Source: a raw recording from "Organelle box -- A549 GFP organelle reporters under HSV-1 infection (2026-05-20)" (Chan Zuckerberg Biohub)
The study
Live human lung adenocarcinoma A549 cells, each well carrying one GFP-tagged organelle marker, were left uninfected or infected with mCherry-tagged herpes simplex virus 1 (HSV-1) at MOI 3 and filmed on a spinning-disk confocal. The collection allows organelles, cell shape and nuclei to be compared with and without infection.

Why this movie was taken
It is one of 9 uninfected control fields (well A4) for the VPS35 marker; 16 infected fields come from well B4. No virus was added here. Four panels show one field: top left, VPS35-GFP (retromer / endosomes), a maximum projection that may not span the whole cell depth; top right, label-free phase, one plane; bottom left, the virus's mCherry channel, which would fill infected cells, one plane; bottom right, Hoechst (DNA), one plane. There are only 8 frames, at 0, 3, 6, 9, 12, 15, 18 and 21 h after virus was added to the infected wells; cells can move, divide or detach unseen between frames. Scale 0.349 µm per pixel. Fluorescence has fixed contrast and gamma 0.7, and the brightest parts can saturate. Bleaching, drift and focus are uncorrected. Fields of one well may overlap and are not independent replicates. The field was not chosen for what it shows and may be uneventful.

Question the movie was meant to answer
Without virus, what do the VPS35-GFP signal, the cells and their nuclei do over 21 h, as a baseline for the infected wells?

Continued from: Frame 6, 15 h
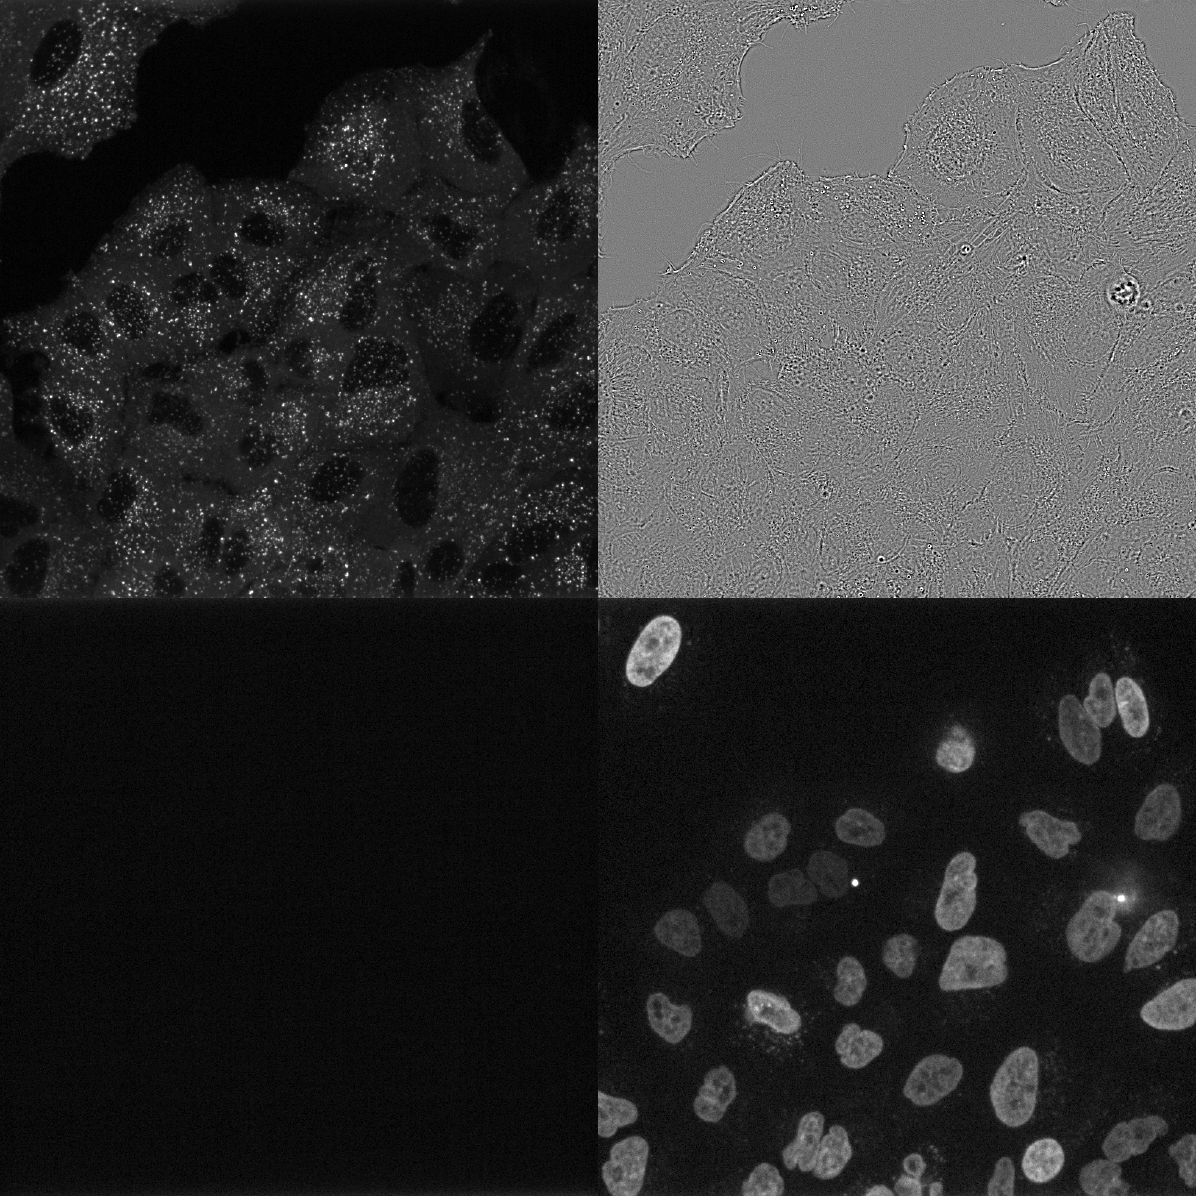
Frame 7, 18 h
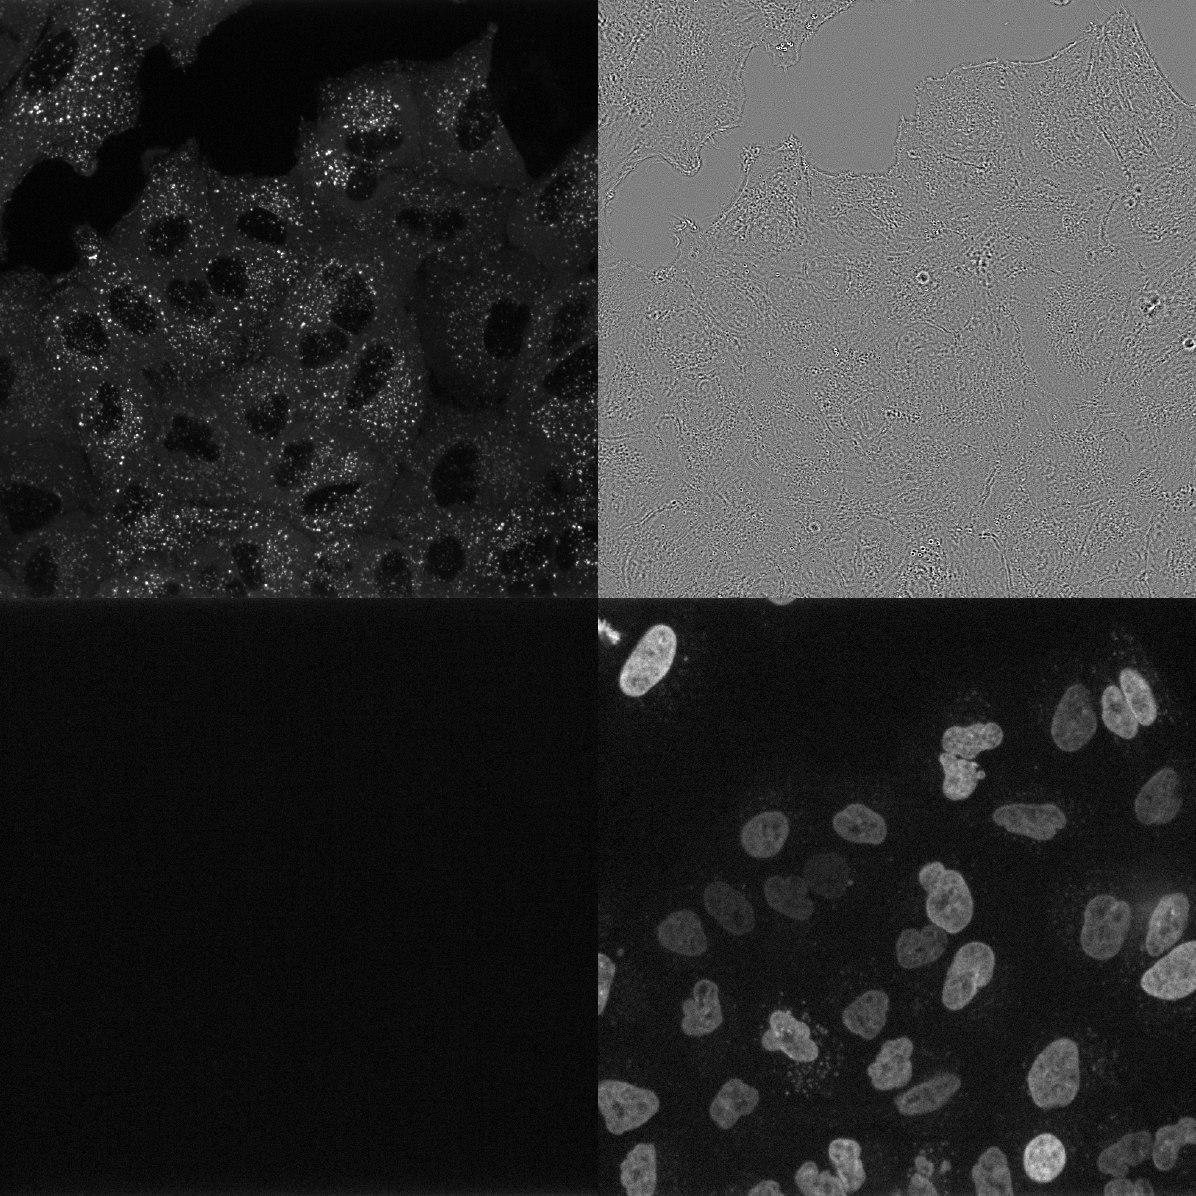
The uppermost GFP-positive cell has probably divided. Its single compact nucleus is replaced by two lobed, abutting ones, the lower with a small bud that may be a micronucleus. VPS35 puncta form a separate cluster beside each nucleus, and the haze is excluded from both, as if each daughter kept its own endosome pool, though a binucleate cell is possible. The loss of nuclear VPS35 exclusion at 15 h now fits early mitosis better than a tilted nucleus.

In the upper-left island, a bright, irregular chromatin mass at the border is probably a mitotic figure, cut off by the field edge. The channel between island and sheet has narrowed from both sides, so spreading has resumed.

The broad nucleus right of centre is narrow and creased again, so that deformation is reversible. The phase-ringed vesicles look smaller, and their Hoechst-positive body has gone, leaving only haze. Phase contrast also drops across the whole field, pointing to a focus change, so this cannot be read as digestion. mCherry stays empty.

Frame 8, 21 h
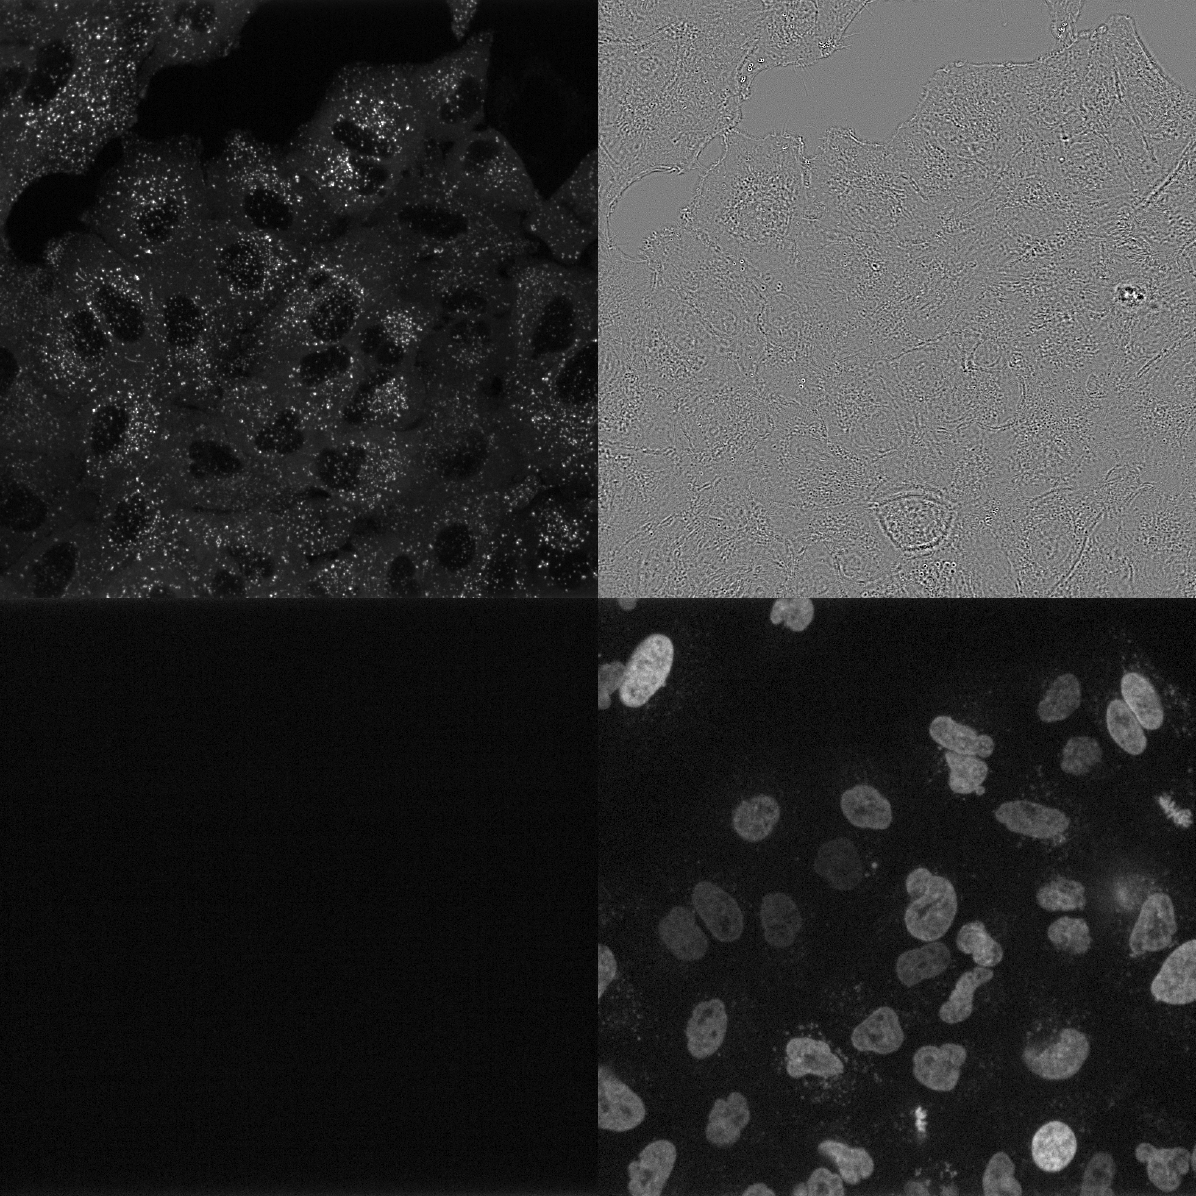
The uninfected sheet is still dividing at the end. Two cells hold metaphase plates: one at the right border and one near the lower border, rounded with a phase-bright rim, where a spindle-shaped nucleus lay at 18 h. Three single nuclei (upper right, right of centre and centre) have each become close pairs, so three mitoses probably passed unseen. In the central pair, a separate cluster of VPS35 puncta lies beside each nucleus. The parent had one large perinuclear cluster at 18 h, so the endosome pool was probably shared between the daughters.

The upper-left island has met the sheet, splitting the channel into two gaps. Two nuclei at its border may be daughters of the 18 h mitotic figure. The uppermost pair still abuts and keeps its small bud.

The vesicle cluster remains visible in phase and the Hoechst haze persists beside it, so its DNA-containing body may simply be out of focus.

As a baseline, endosomes reposition and cells divide, and VPS35 stays punctate and cytosolic without widespread death or mCherry, though the cytoplasmic GFP signal is about 30% lower than at 0 h.

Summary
VPS35, the retromer scaffold, cycles between cytosol and endosomes, where it helps return cargo to the plasma membrane; its role in retrieving CI-MPR to the Golgi is disputed [PMC7420817]. These uninfected A549 cells kept both pools throughout: many VPS35-GFP puncta, probably endosomes, over a haze excluded from interphase nuclei. The puncta moved without virus. In the uppermost GFP-positive cell they loosened at 6 h, regathered beside the nucleus by 12 h, covered it at 15 h, probably as it entered mitosis, and sat beside each of two abutting nuclei at 18 and 21 h.

The sheet spread and sealed its internal gaps by 6 h, reopened some as cells rounded at 9 h, and had closed them by 12 h. It densified at 15 h and met the upper-left island by 21 h; GFP-positive cover rose from about 69% to 83% of the field. Division was spread through the movie: four mitotic figures at 9 h, probably one at 18 h and two at 21 h, with new nuclear pairs at 3, 9, 12, 15, 18 and 21 h. Three other control fields show mitotic figures at differing times, so separate waves are not established. Visible nuclei rose from roughly 28 to 44, through division and probably some immigration.

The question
This field answers the question partly. Qualitatively the baseline is clear. VPS35 stays punctate and cytosolic; cells spread, divide and crowd; nuclei indent and unfold reversibly (12–18 h); mCherry stays at background. I saw no widespread rounding or detachment that persisted, and no definite death.

The baseline is not flat in brightness. Cytoplasmic VPS35-GFP fell by about 29% over 21 h, and by 14–26% in three other control fields; Hoechst dimmed too. Bleaching, thinning of spreading cells and real loss cannot be separated, so a similar decline in infected wells is not evidence of a viral effect. In one infected field opened for contrast, mCherry rose from 6 h, cells retracted and rounded, and Hoechst came to outline nuclear rims by 12 h; none of this was seen here.

Transient rounding, loss of the nuclear void during mitosis, endosome clustering and lobed nuclei cannot by themselves be credited to HSV-1. Three-hour gaps hide most divisions, and one field cannot give rates for the well.

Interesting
1. VPS35 clusters beside individual nuclei appear, loosen and are probably shared at division, but the field shows no overall move toward nuclei. Median puncta-to-nucleus distance fell from 5.6 to 4.6 µm only as cytoplasm itself came closer to nuclei (6.3 to 5.0 µm for random points); the ratio stayed at 0.84–0.92 without a trend. Confidence is moderate, since nearest-nucleus distance misses one-sided clustering. Test with a centrosome marker, cell outlines and shorter intervals.

2. Neighbouring nuclei differ strongly in Hoechst brightness, with an especially dim group at upper left (12–21 h), some descended from nuclei already dim at 0 h. Dye efflux (a Hoechst-low A549 fraction expresses more ABCG2 [PMC2234429]), DNA content or focal position could each contribute. The difference is clear, its cause uncertain. Test with an ABCG2 inhibitor, z-stacks and a histone reporter.

3. The phase-ringed vesicles with Hoechst-positive bodies travel with nearby cells (6–15 h), suggesting that living cells engulf apoptotic remnants. Confidence is moderate for attachment or uptake and low for digestion, because phase contrast fell field-wide at 18 h and haze remains at 21 h. Test with z-stacks, a membrane label, and LAMP1 or a pH-sensitive dye; VPS35 depletion would show whether retromer matters.

